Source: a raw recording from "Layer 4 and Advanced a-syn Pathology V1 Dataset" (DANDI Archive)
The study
Alpha-synuclein preformed fibrils, which seed Lewy-like aggregates, were injected into mouse primary visual cortex (V1), and neuronal calcium was later imaged there in vivo: in layer 4 at 3-6 months, and in another mouse line at an advanced stage.

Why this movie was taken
It is one of many recordings collected to follow V1 activity after injection; it was not picked for any event. It is a spontaneous activity run in live Scnn1a-Cre:GCaMP8s mouse 1302, 5 months after injection; whether this mouse got fibrils or was a control is not stated. Two-photon imaging of GCaMP8s, a calcium indicator mainly in layer 4 excitatory neurons, brighter when they fire; it does not label aggregates. Left: fluorescence, fixed contrast. Right: same field, dF/F above each pixel's 30th percentile in this clip, black 0% to white +105%; fine speckle is noise, embossed edges are tissue motion. A 59.6 s excerpt (raw frames 1887-2486 of 3000, 10 per s), 4 averaged per frame, so 0.4 s per frame; brief events are blurred. Rigidly aligned (largest shift 5 px), smoothed, no bleaching correction; may be rotated or mirrored. No scale.

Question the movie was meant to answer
During a spontaneous run, which cells in this field change in calcium signal, when, how strongly, and are changes separate or shared between cells?

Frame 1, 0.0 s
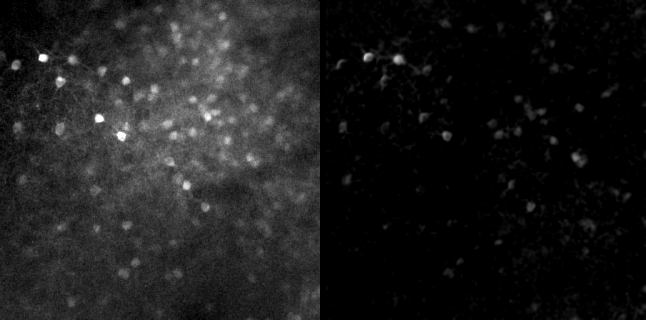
Layer 4 excitatory neurons of the visual cortex are the main cells here, reporting their own firing through GCaMP8s. Spikes open voltage-gated calcium channels, calcium binds the sensor, and fluorescence rises quickly, then falls as calcium is pumped out or buffered. Layer 4 is V1's main thalamic input layer, and its cells also excite one another. In a spontaneous run, firing therefore reflects thalamic drive, recurrent activity and behavioural state, any of which could recruit cells singly or together. Alpha-synuclein aggregates could alter this by disturbing synapses or excitability, but they are unlabelled and this mouse's treatment is unknown, so the clip can show activity but not its link to pathology.

At the start, the population is modestly active. Two neighbouring neurons in the sparse cluster at one edge of the field carry the strongest calcium elevations, while many other somata, including a close pair in the denser region, are only weakly above their baselines. Resting brightness is a poor guide to activity: one of the brightest somata shows little dF/F, probably because of high expression or resting calcium. The diffuse glow around the dense group probably comes from neuropil and out-of-focus cells. One frame cannot tell whether these elevations are rising, decaying or shared.

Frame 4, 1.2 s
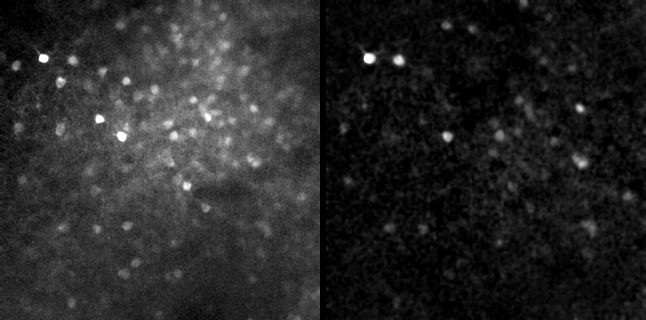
A subset of layer 4 neurons is accumulating calcium, each on its own course. One soma on the far side of the dense group climbs from weak to strong over about 0.8 s, then levels off. In other preparations GCaMP8s responds to spikes much faster than this, so the cell probably fired repeatedly, its calcium entry outpacing clearance. The outer neuron of the strong edge pair also rises, while its partner stays high. One very bright soma between the edge cluster and the dense group strengthens too, so high resting fluorescence does not preclude firing.

Within the touching pair, dominance shifts from one cell to the other, suggesting separate spiking, while a few other somata fade. Overlapping rises could still reflect shared drive. The faint field-wide lift at 1.2 s could be neuropil activity or a global intensity change.

Correction: some weak, crescent-shaped elevations at the start have vanished and were probably tissue motion.

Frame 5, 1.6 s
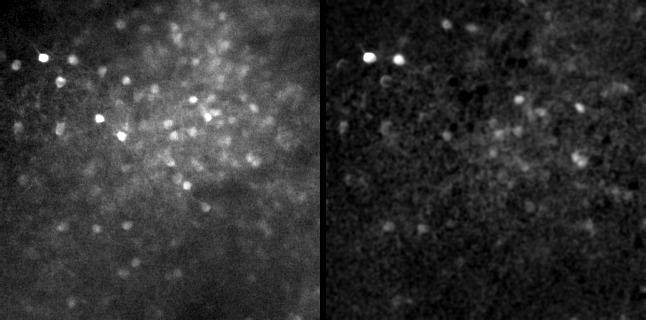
Activity spreads to more cells inside the dense group of layer 4 neurons, while the tissue shifts at the same moment. One soma there doubles its signal within 0.4 s and a nearby cell emerges from near baseline, consistent with fresh spiking in both. The glow around them also strengthens. Shared drive or neuropil activity could produce this, but so could a change of focal plane.

Motion is evident because several somata dip below baseline together and others show crescent edges. The sharp fall of the very bright soma between the edge cluster and dense group is therefore ambiguous: it may have stopped firing and be clearing calcium, or have moved partly out of focus. The strong edge pair and far-side soma stay high, probably from continued firing or slow calcium clearance.

The touching pair is now almost balanced, because the lagging cell climbs to about 60% as its partner stops rising. Neighbours that follow different courses within 0.4 s still favour separate spiking, since a sideways shift smaller than the gap between them would not produce this by itself.

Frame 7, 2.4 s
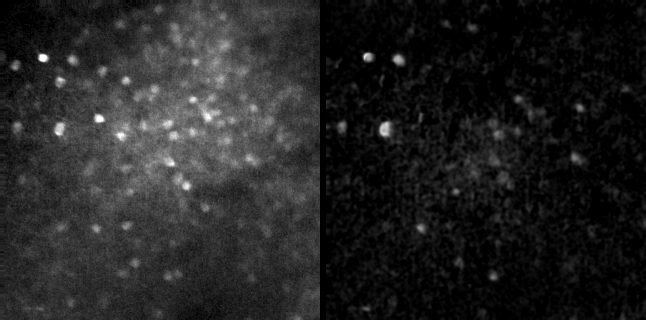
One layer 4 neuron at the edge of the field starts a strong calcium event while much of the population quietens. Lying in the sparse cluster away from the strong pair, it climbs from barely above baseline to one of the strongest signals in two steps over 0.8 s, probably through repeated spiking. Motion may sharpen its bright flank, but the whole soma also brightens in raw fluorescence. A small soma in the sparse region beyond the dense group also rises and stays up, while its close neighbour shows little change, favouring cell-specific firing.

Meanwhile the strong edge pair, the far-side soma, the touching pair and the upper active soma of the dense group all weaken, consistent with reduced firing and calcium clearance. The surrounding glow falls too, so focus or overall intensity may exaggerate this shared decline. The new rises oppose that trend, so a common imaging change cannot explain them. Together they suggest that active cells are partly replaced, rather than the whole network rising and falling as one.

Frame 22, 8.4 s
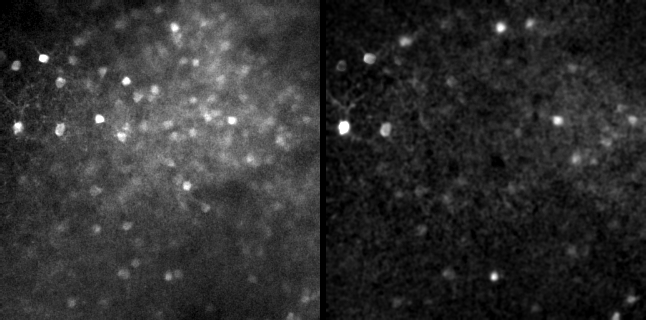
A second neuron at the sparse edge enters a sustained calcium event, while the neuron that was rising at 2.4 s peaks and partly recovers. The newcomer is bright by 3.2 s and still is at 8.4 s, probably because repeated spiking keeps replenishing its calcium. Fine branches beside it also light up, probably its dendrites filling with calcium through back-propagating spikes or synaptic input.

Other layer 4 cells follow their own timing. One at the far border of the dense group builds between 4.4 and 6.4 s and stays strong. The small soma in the sparse region strengthens, with its neighbour much weaker. One of the original strong edge pair fades and then rises again, but its partner does not, which favours separate firing.

By 8.4 s a dense-group neuron has risen abruptly, several nearby cells are active and the surrounding glow strengthens, suggesting some shared local drive. The field-wide dip around 4.4 s and recovery may partly reflect focus or intensity changes, so the glow is weaker evidence than the individual somata.

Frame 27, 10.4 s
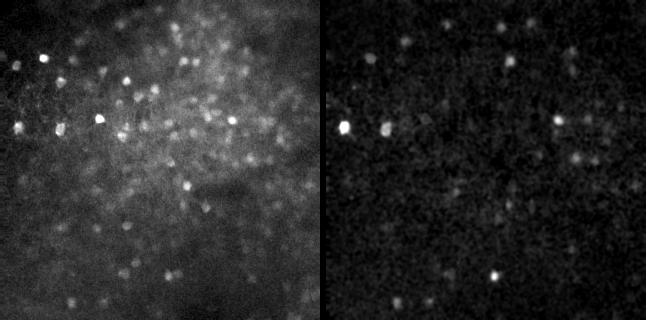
Sustained firing in a few layer 4 neurons outlasts a brief, broader surge. The abruptly activated dense-group neuron peaks around 9.2 s and stays high, as does the strongest edge neuron, probably because continued spiking keeps calcium entry ahead of clearance. Around them, several far-side cells rise well beyond the glow by 8.8-9.2 s and mostly fade by 10.4 s. That fits a short episode of shared local drive. The glow is poorer evidence: it lifts by roughly a quarter over the whole field at once, which a change of intensity or focus could also do, and tissue motion overlaps it.

A different dense-group neuron appears by 10.0 s and brightens further at 10.4 s. Its immediate neighbour stays near baseline and the glow is falling, which favours its own spiking. The brightest far-border soma declines over about 1.6 s, from above 90% at 8.4 s to about a third by 10.0 s, and then holds there, so its spiking probably slows rather than stops at once. Two edge neurons dim and brighten in opposition around 9.2 s, but shifting focus could explain this.

Correction: the edge neuron's branches vanish by 8.8 s while its soma stays bright, so focus may have revealed them, weakening the evidence for dendritic calcium entry.

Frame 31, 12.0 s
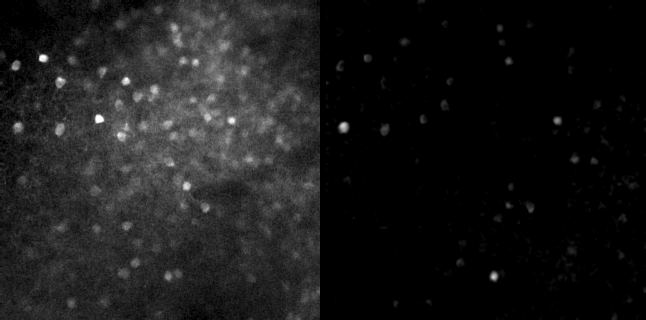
The brief shared surge gives way to quieter firing, with a few layer 4 neurons outlasting it. The dense-group neuron that appeared around 10.0 s stays high until 10.8 s, then fades steadily to a weak signal by 12.0 s. Its immediate neighbour keeps its raw brightness, so this is probably the cell's own calcium clearance after a short burst. The other strong dense-group neuron declines more slowly, while the strongest edge neuron and the small soma in the sparse region stay well above baseline, probably through continued spiking.

The surrounding glow rises slightly at 10.8 s, then drops almost everywhere below the display floor by 12.0 s. Quieter neuropil could contribute, but cell outlines sharpen in the raw image at the same time, so a change of focus or intensity is likely. Weak, crescent-edged elevations, including one beside the dark streak near the dense group, emerge during these shifts and are therefore poor evidence of newly recruited cells.

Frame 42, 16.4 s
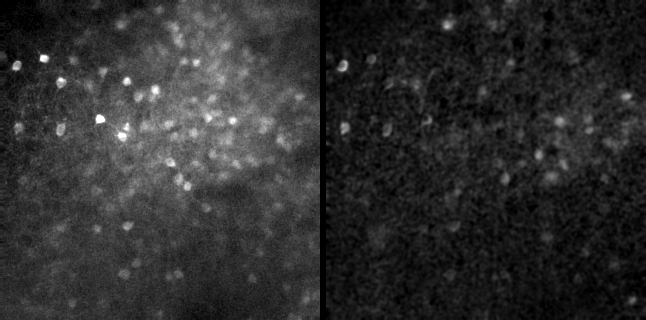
Most of the layer 4 population quietens, one dense-group neuron fires alone, and then a broader rise begins. The strongest edge neuron and the small soma in the sparse region hold until 12.8 s but are weak by 14.4 s, so their sustained firing has probably stopped and calcium is being cleared. Meanwhile a neuron on the dense group's border near the dark streak appears by 13.6 s and strengthens until 15.6 s, in raw fluorescence too. It falls by 16.4 s as its immediate neighbour stays raised, which suggests separate spiking.

Between 15.6 and 16.4 s, several far-side somata brighten along with the glow around them, including a bright cell that had dimmed after 12.0 s. Shared thalamic or recurrent drive could recruit them, perhaps with arousal. However, the tissue also shifts by 16.4 s, leaving ring- and crescent-shaped edges on cells at the sparse edge, so the compact far-side somata are better evidence of firing than the field-wide lift.

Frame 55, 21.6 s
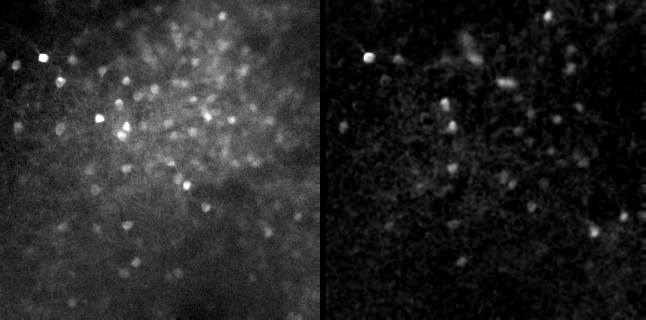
Firing passes through different layer 4 neurons in sequence, and a wider set becomes active by 20.8 s. The far-side rise peaks near 16.8 s and then declines over a few seconds: its stronger somata keep most of their signal at 17.2 s and one rises again by 18.0 s. Shared drive that tapers could do this, but their unequal declines favour individual firing. A sparse-edge neuron peaks around 18.0 s and is weak by 19.2 s. Next, a soma just beyond the dark streak and another in the sparse region rise, then fade by 21.6 s, consistent with short bursts followed by calcium clearance.

From 20.0 to 21.6 s, several dense-group cells, a soma at the group's outer end and a bright edge neuron become active. Their overlap could reflect shared drive, but their staggered timing suggests individual spiking. The image blurs around 19.2 s as the tissue moves, and afterwards some resting somata have faded from raw fluorescence while others have appeared. The focal plane has therefore probably shifted and adds to this recruitment.

Correction: one ring-edged sparse-edge signal at 16.4 s became a compact rise by 18.0 s, so it was probably partly genuine activity.

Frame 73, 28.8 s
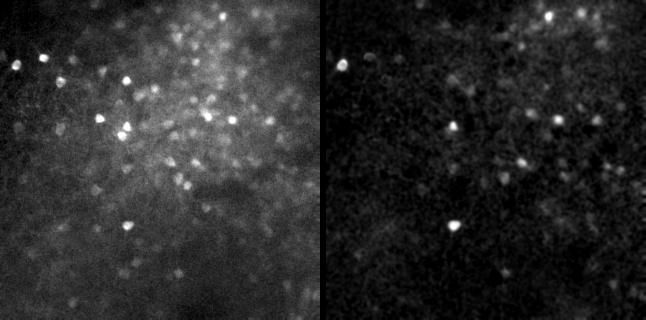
Firing keeps passing between layer 4 neurons, then several become active together by 27.6 s. The brightest edge neuron fades from 22.8 s and is nearly at baseline by 28.8 s. Meanwhile, two dense-group neurons rise, one by 22.8 s and the other by 24.0 s, then decline over several seconds, consistent with bursts followed by slowing spiking and calcium clearance. A soma near the dark streak peaks at 24.0 s while its touching neighbour stays weak.

An isolated neuron outside the dense group builds from 25.2 s and remains strong, probably through repeated firing. Between 26.4 and 27.6 s, the cell touching the very bright soma that fired at 1.2 s and a dense-group neuron rise sharply and others nearby strengthen, so brief shared drive is possible. By 28.8 s another edge neuron is strong and the outer-end soma has recovered with some neighbours. A slow change of focal plane continues through this period, so gradual elevations are weaker evidence of firing than these abrupt ones.

The very bright soma itself stays weak at both 27.6 and 28.8 s while the cell against it reaches 80-100%, which favours separate spiking in this second touching pair too. The pair from the opening seconds stays near baseline.

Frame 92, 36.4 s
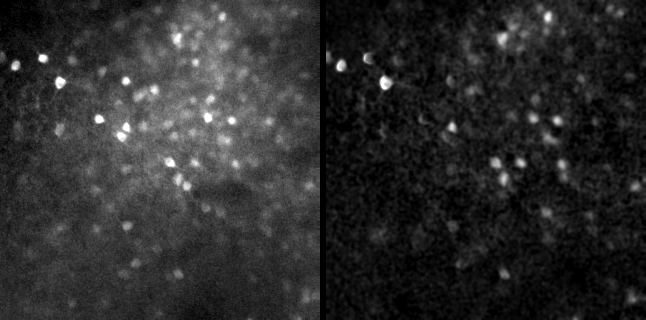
Activity shifts from an isolated layer 4 neuron to a lasting, staggered set of cells in the dense group. The isolated neuron stays strong until 31.2 s, then declines over about 4 s and is weak by 36.4 s, in raw fluorescence too, consistent with its spiking tapering off and calcium being cleared.

Near the dark streak, one soma stays raised throughout, a second builds to a peak at 31.2 s and remains raised, and a third peaks at 35.6 s. Local recurrent drive could sustain this cluster, but the different onsets suggest separate spiking. Slow focal drift probably adds to the long elevations, because several resting somata elsewhere are missing from raw fluorescence over the same period. Two adjacent somata nearer the edge cluster peak together at 33.6 s and have declined by 35.2 s, fitting brief common input.

The active cell beside the very bright soma switches off by 31.2 s and fires again by 35.2 s. That soma brightens weakly around 34.0-34.4 s, before its partner's new burst is strong, again on its own course. One edge neuron stays near the display ceiling from 32.0 to 33.6 s, fades, then surges at 36.4 s. Branches reappear beside it, but crescent edges on neighbours show motion, so dendritic calcium entry remains uncertain.

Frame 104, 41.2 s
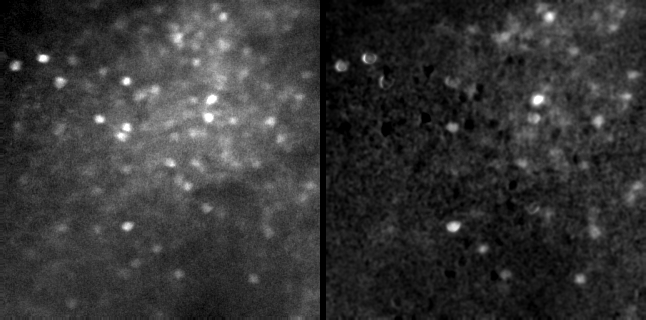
One dense-group layer 4 neuron escalates as other bursts end. It is weak at 36.4 s, reaches about 60% at 38.4 s, slips back by 39.2 s, then climbs through 40.0 s to the display ceiling at 41.2 s, probably because renewed spiking makes calcium entry outpace clearance. Its immediate neighbour stays roughly steady, so the climb looks cell-specific. Just above them, another soma flashes at 37.2 s and has halved by 38.4 s, fitting a short burst. The surging edge neuron stays strong at 37.2 s, then declines towards baseline, consistent with spiking stopping and calcium being cleared.

In the sparse region, two somata rise together by 38.0 s, but one then fades while the other dips and climbs again; any common input did not keep them synchronised. Several far-side somata brighten in staggered order between 38.0 and 40.4 s.

The cluster near the dark streak persists until 40.4 s and then breaks up unevenly: two of its somata fall sharply by 41.2 s while the long-raised one barely dims. Rings, sub-baseline spots and blurred raw somata accompany this, so tissue motion may explain much of the loss, and the somata newly appearing then are uncertain too.

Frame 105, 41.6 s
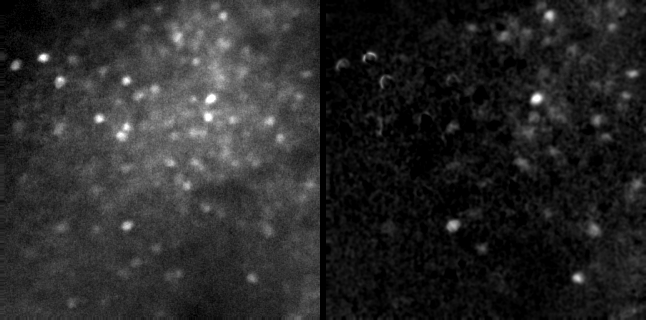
A few layer 4 neurons keep their calcium high while the population signal around them falls within 0.4 s. The dominant dense-group neuron stays near the display ceiling, probably because spiking continues, while its immediate neighbour dims to a weak signal. The isolated soma outside the dense group, already raised for two seconds, loses about a quarter to a third of its signal but stays compact. In the sparse region, one soma brightens against the falling glow as smaller ones weaken or disappear, which again favours separate firing.

The active cell beside the very bright soma fades too, but this is weaker evidence that its spiking stopped. Edge neurons still carry crescent edges and the tissue is still shifting, so focus or an overall intensity change probably contributes to the shared decline, alongside any quieter neuropil.

Correction: not all the somata newly seen at 41.2 s need be doubted, since the sparse-region one keeps brightening as a whole soma while the field dims and is more likely firing.

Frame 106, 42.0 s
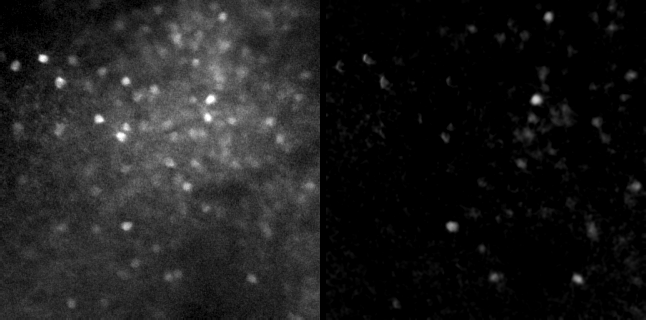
Calcium stays highest in the same few layer 4 neurons while the remaining population signal falls again, so individual cells are outlasting whatever lowers the field. The dominant dense-group neuron has dropped below its near-ceiling level but is still among the strongest. The isolated soma and the brightest sparse-region soma dim by a similar fraction, about 30%. Slower spiking with calcium clearance could explain these declines, but the field-wide drop in intensity, of about 8%, accounts for part of them.

That drop takes most of the surrounding glow below the display floor. Somata begin to look sharper in raw fluorescence and the crescents on edge neurons shrink, and resting somata that had been missing for about twenty seconds start to return. The tissue is therefore probably settling back into its earlier focal plane, so neuropil silence need not be the main cause.

Against the decline, one or two adjoining somata in the sparse region and a weak cell above the dominant neuron emerge. Firing is possible, but the sparse-region somata also become better resolved in raw fluorescence, so refocusing could have revealed them.

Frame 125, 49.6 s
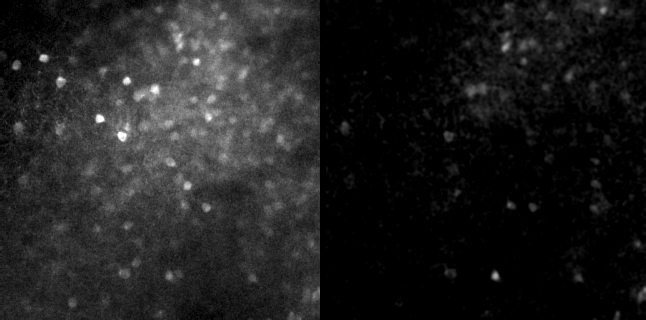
The last strong layer 4 cells fall quiet, and firing passes through a new series of neurons. By 43.2 s the dominant dense-group neuron is weak and the isolated soma almost at baseline, consistent with spiking stopping and calcium being cleared. Two adjacent somata on the dense group's edge-cluster side begin to rise by 43.2 s, but only one becomes strong, at 43.6 s, so any common input did not drive them equally.

A dense-group neuron flashes by 45.6 s and then decays. A soma just beyond the dark streak builds to a peak at 47.2 s and is weak by 49.6 s. One of the adjoining sparse-region somata fires strongly from 48.0 s with its partner weak, again favouring separate spiking.

Glow lifts almost everywhere at 45.6-47.2 s, so a focus or intensity change probably contributes. By 49.6 s it is concentrated around the far side of the dense group, where two adjacent somata also brighten, making local neuropil activity or shared drive more plausible.

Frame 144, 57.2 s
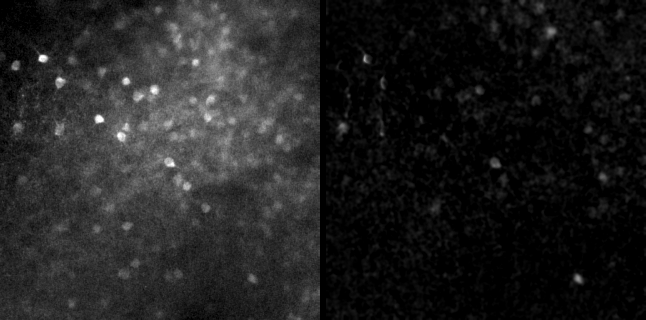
Two layer 4 neurons on opposite sides of the field fire strong, staggered bursts while most of the population stays quiet. A sparse-edge neuron jumps from weak to near the display ceiling by 50.8 s. A sparse-region soma is still weak then, but matches it by 52.0 s. Both decline over several seconds, much slower than GCaMP8s usually decays after brief firing, so spiking probably tapers rather than stops. The edge neuron is weak by 56.0 s, while the other stays elevated.

A second edge neuron is strong at 50.8 s but weak by 52.0 s, so any shared input ended with different firing durations. Two adjacent dense-group somata are raised together at 50.8 s, but by 53.6 s only one stands out. Another dense-group neuron becomes a compact signal by 57.2 s, brighter in raw fluorescence too, consistent with new firing.

Branches beside the edge cells appear during their burst, but return at 57.2 s with weak somata and crescent edges, further favouring motion or focus over dendritic calcium entry.

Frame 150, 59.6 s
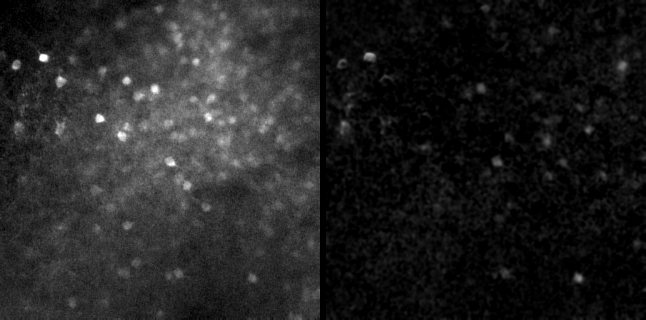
One sparse-edge layer 4 neuron fires a strong burst after almost the whole field dips. At 57.6 s somata, glow and even background speckle fall together, pointing to an intensity or focus change rather than simultaneous silence. The edge neuron then climbs to near the display ceiling by 58.4 s, holds at 58.8 s and is moderate by 59.6 s, consistent with spiking slowing and calcium being cleared.

Two processes joined to its soma brighten with the rise and vanish by 58.8 s. Dendritic calcium entry with faster clearance is more plausible here than for the earlier branches, but one process was already visible at 57.2 s, so focus may contribute.

A dense-group neuron peaks later, at 58.8 s, and several far-side somata brighten with the glow at 59.2 s, mostly fading by 59.6 s. Brief shared drive is possible, but the differing onsets still favour largely separate firing. The sparse-region soma stays elevated, dimming and recovering on its own course.

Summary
Layer 4 excitatory neurons report their spiking through GCaMP8s: calcium enters when they fire, then is cleared. Thalamic input, recurrent excitation and behavioural state could all drive this spontaneous activity, but none was measured here.

Activity passed through changing small sets of cells. An edge pair led at 0 s, then two other edge neurons rose between 2.4 and 8.4 s, one staying high until about 12.8 s. Broader, partly shared rises came near 9.2, 16.8, 20.8 and 27.6 s, with a quieter spell around 12-15 s. From about 20 to 41 s more cells were raised, including a staggered group near the dark streak. A dense-group neuron escalated to dominate at 41.2-41.6 s and was weak by 43.2 s. Staggered edge and sparse-region bursts followed at 50.8-52.0 s, and a last edge burst at 58.4 s.

Part of the raised period is probably not firing. Some resting somata faded from raw fluorescence from about 19-21 s and returned at 42-43 s, while others appeared, which fits a slow focal shift and its reversal. Brief field-wide swings, notably around 4.4, 9.2, 12, 41-42 and 57.6 s, changed resting structures and glow by similar fractions, so they are poor evidence of network silence or recruitment.

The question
The movie answers this partly. Which cells changed and roughly when is clear for the strong, compact somata: edge cells at 0, 8.4 and 21.6 s, a dense-group cell at 41.6 s, and a sparse-region cell at 41.6 and from 51.6 s. The strongest reached about the +105% display ceiling; most others were much weaker. Strength is relative to each pixel's own baseline and is not a spike count.

Most large changes looked separate: onsets were staggered, and touching or adjacent cells often diverged (1.2-2.4, 27.6-31.2 and 48.0 s). Brief sharing is plausible near 9.2, 27.6 and 33.6 s, but focus, glow and 0.4 s averaging leave its extent unresolved, and slow elevations between 20 and 41 s are uncertain. Nothing here links activity to alpha-synuclein.

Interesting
1. Some neurons stayed elevated for several seconds (about 3.2-12.8 s and after 52.0 s). GCaMP8s is the slow-decaying member of its family, yet its signal halves in roughly 0.2 s in fly visual neurons (PMC10060165). Prolonged or tapering spiking is likely; slow calcium clearance is possible. Moderately sure of the elevation, unsure of the cause. Test with targeted electrical recording during imaging, and compare fibril and control mice.

2. Close neighbours often diverged, in two different touching pairs: one at the far side in the opening seconds, and one formed by a very bright soma and the cell against it after 27 s. They may receive different inputs or differ in excitability. Moderately sure, because out-of-focus signal and motion can mix neighbours. Test with faster imaging, neuropil subtraction, paired recordings and visual stimulation to compare their tuning.

3. The brightest soma between the edge cluster and dense group changed little for most of the clip, rising to at most about 50%, near 32 s. High expression, raised resting calcium or steady firing hidden by the percentile baseline could explain it; ill health is a guess. Sure of the brightness, unsure of the cause. Test with calcium-lifetime imaging, electrical recording and later phospho-synuclein staining of the same cell.

4. The slow shift between 20 and 41 s could mimic a lasting active state. Arousal or movement could both shift the tissue and raise firing, a guess here. Axial shifts of several micrometres are known to alter signals in awake mouse cortex (PMC7318612). Fairly sure of the focal change, unsure of its cause. Test with an activity-independent marker, a reference volume and running or pupil records.

